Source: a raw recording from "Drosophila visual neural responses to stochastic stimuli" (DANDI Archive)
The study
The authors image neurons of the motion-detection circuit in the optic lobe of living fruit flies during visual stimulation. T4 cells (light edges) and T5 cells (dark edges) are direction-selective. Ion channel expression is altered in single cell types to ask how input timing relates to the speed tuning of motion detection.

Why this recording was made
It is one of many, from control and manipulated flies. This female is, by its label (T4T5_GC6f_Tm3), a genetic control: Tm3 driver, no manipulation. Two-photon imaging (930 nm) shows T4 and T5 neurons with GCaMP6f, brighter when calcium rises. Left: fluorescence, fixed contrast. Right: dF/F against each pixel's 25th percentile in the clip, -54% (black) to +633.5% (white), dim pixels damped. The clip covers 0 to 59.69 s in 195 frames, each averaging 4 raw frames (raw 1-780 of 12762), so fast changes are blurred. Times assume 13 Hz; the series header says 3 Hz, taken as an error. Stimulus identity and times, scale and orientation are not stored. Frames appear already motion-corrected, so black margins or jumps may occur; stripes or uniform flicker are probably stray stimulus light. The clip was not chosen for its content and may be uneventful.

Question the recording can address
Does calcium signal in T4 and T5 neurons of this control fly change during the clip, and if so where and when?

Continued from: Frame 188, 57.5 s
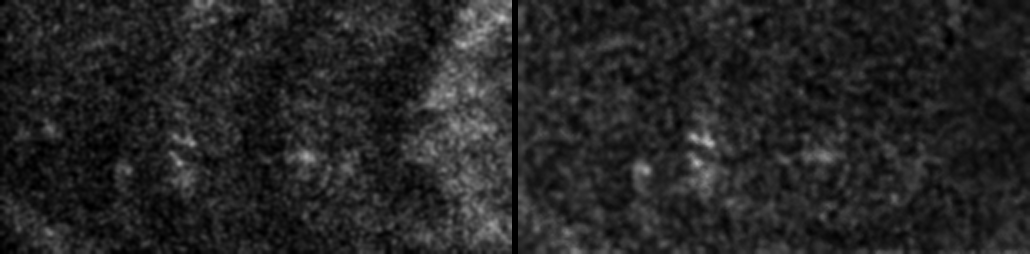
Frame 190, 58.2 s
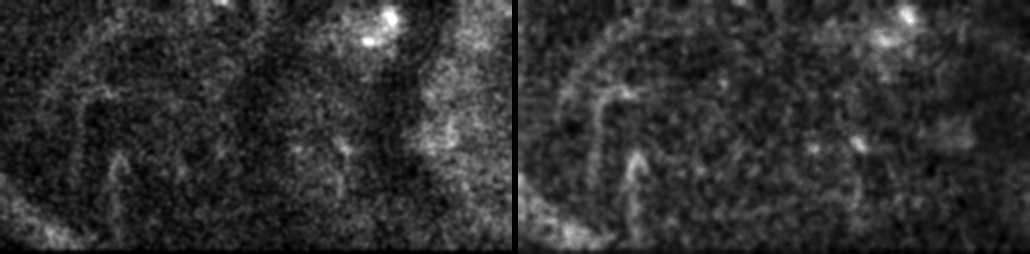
T4 or T5 neurites repeat a sequence seen in the first brightening, with activity leaving the farther band and reappearing at the upper end of the nearer one. The farther band's lower patches are only haze by 57.8 s and have merged into background by 58.2 s. In the upper nearer band, a cluster is visible in fluorescence with little dF/F at 57.8 s, then two spots become intense in both by 58.2 s, brightening in place. This is the site that rose at 9.2–9.8 s, after the same lower farther-band site had peaked. Mid-band, the earlier patch shrinks while a spot with a thin tail appears nearer the dense mass.

On the far side, labelled tissue in the lower corner brightens by 57.8 s and thin, bent processes, probably axons, sharpen together by 58.2 s. They lie where such processes stood at 9.8–10.5 and 34.5 s. Return at the same stage of each brightening suggests stimulus-driven calcium in these neurites. A small movement evoked by the stimulus each time could look similar and cannot be excluded.

The haze keeps rising, and the far spot, already dim from slow fading, is near the noise and says little about focus.

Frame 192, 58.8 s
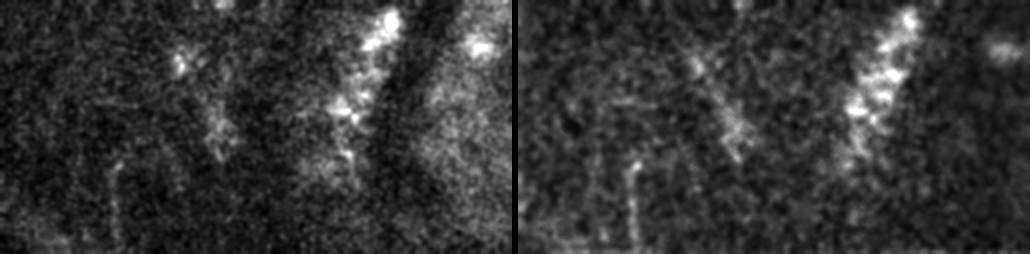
T4 or T5 terminals along the upper half of the nearer band are now responding together, and the farther band joins within about 0.6 s. At 58.5 s GCaMP6f intensifies in the upper cluster and a diffuse rise links it to the mid-band spot. By 58.8 s this has become a chain of compact patches on the side facing the dense mass, while the mid-band spot itself weakens. In the farther band, upper and mid-band patches emerge from faint haze at similar levels. The chain lies where one formed at 10.5 s and grows in the same downward order, so a similar stimulus has probably returned; in between, at 34.5 s, the other side of the band led. Recruitment at the usual sites in both bands suits a shared stimulus reaching retinotopic terminals in two layers.

The dense mass rises too. A compact spot in its upper part roughly doubles above the haze by 58.8 s, at a place that also brightened near 10.8 s, and the whole mass is more than a quarter above rest. Local calcium entry is therefore likely there.

The far-corner tissue fades and one bent process is nearly lost. Calcium decline fits, though a slight focus shift may contribute. The haze levels off, so the display's brightening has probably slowed.

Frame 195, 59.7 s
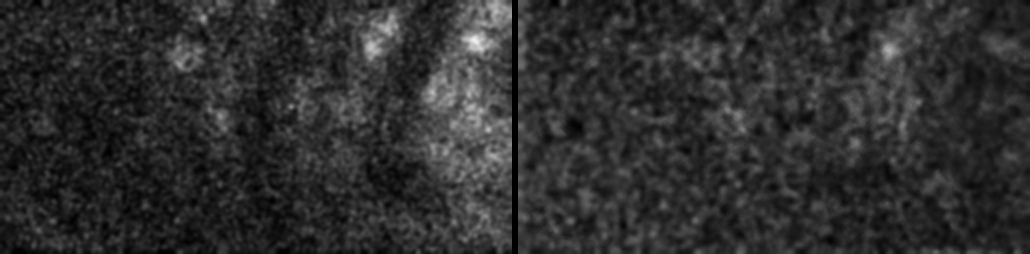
T4 or T5 terminals in both bands lose most of their calcium together, as expected if shared drive stops and calcium is cleared, but the response is not fully over when the clip ends. The nearer band's GCaMP6f chain is still intense at 59.1 s, when the farther band's mid-band patch peaks. By 59.4 s the mid-band spots have dropped while the upper cluster lingers. By 59.7 s the upper nearer cluster and the farther band's mid-band patch each keep about a third of their peak rise, and the farther band's upper patch more. This upper-last fade is opposite to that near 35.4 s. A small spot between the bands persists to 59.4 s, outlasting its neighbours.

The haze stays well above its dark level, so the display is probably still bright and motion, rather than light, has ended. Against this background, residual patches look weak in dF/F but remain above their resting level, so they report calcium that has not yet cleared more than standing indicator.

The dense mass stays elevated: its compact upper spot has lost about half of its rise, while the rest has not begun to fall, as in the first brightening, when it outlasted the bands. The bent process disappears in parallel, through clearance or defocus.

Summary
T4 and T5 neurons compute motion direction, T4 for light edges and T5 for dark, and send axons to four direction-tuned lobula plate layers. GCaMP6f reports their calcium. In this control fly, two bands of labelled neurites, probably terminals, alternated between near-resting calcium and five local response periods: about 7.4–12 s, 20.6–25 s, 32–37 s, 46.5–49.5 s and 56–59.7 s, the last unfinished. Each coincided with a change in a uniform haze, probably stray stimulus light: rising at about 7–13, 32–37 and from 55.5 s, falling at about 20–26 and 44–50 s. Between changes, whether bright or dark, the bands were mostly quiet, as expected of motion detectors that ignore steady light. Responses during brightening were strongest and suit T4; those during darkening suit T5. Averaged resting label resolves each band into two columns, four in all, matching the number of lobula plate layers, and different columns dominated in different periods. Sites were often recruited in order, as retinotopic terminals crossed by an edge would be. The dense mass also rose during the brightenings, by up to about half above rest in the first, but not during the darkenings. Small focus changes cannot be excluded.

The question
Yes, calcium signal changes. Where: in compact patches of both bands, in the dense mass during brightenings, and probably in thin far-side processes. When: the five periods above. The best evidence is 32.0–33.2 s, where one farther-band patch stayed bright in place, and 33.5–35.7 s, when activity passed from upper to middle to lower sites while the far spot stayed put. The long plateaus of raised dF/F at 13–20 and 37–44 s, about 100% in dim tissue and 40% over the mass, are not evidence of calcium, because they are nearly additive and also cover unlabelled tissue. The movie begins near baseline at 0.0 s; at 59.7 s some patches were still elevated. T4 cannot be separated from T5 by label, stimulus direction and speed are not stored, and there is no manipulated fly here for comparison.

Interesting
1. The haze repeats about every 24.3 s (rises starting near 7.1, 31.7 and 55.7 s), with a fall between, and responses follow both. Three other control flies of the dataset show haze rises and falls at nearly the same times, so stimulus epochs rather than an internal rhythm probably set the timing. High confidence in the link, moderate in the stimulus being moving light and dark edges; the clock rests on an assumed frame rate. Test: align the full recording with stimulus logs.

2. Recruitment order and dominant column varied: lower to middle in the first darkening (20.9–23.7 s), upper to lower in the second (46.5–48 s); the nearer band's mass-facing column in the first and third brightenings, its other column in the second. Different motion directions reaching different layers would explain this. Moderate confidence in the pattern, low in which layer is which. Test: map preferred directions with moving edges, using separate T4 and T5 drivers.

3. Thin far-side processes and corner tissue brightened in the same places in all three brightenings (about 9–10.5, 34–35.5 and 57.8–58.8 s) but not in the darkenings. Stimulus-driven calcium in axons is likeliest; a movement evoked each time is the main rival. The dense mass's brightening-only rise would suit T4 dendrites in the medulla, but its identity is unknown. Moderate confidence in the recurrence, low in the identities. Test: image a calcium-insensitive red marker in the same cells, and label T4 alone.

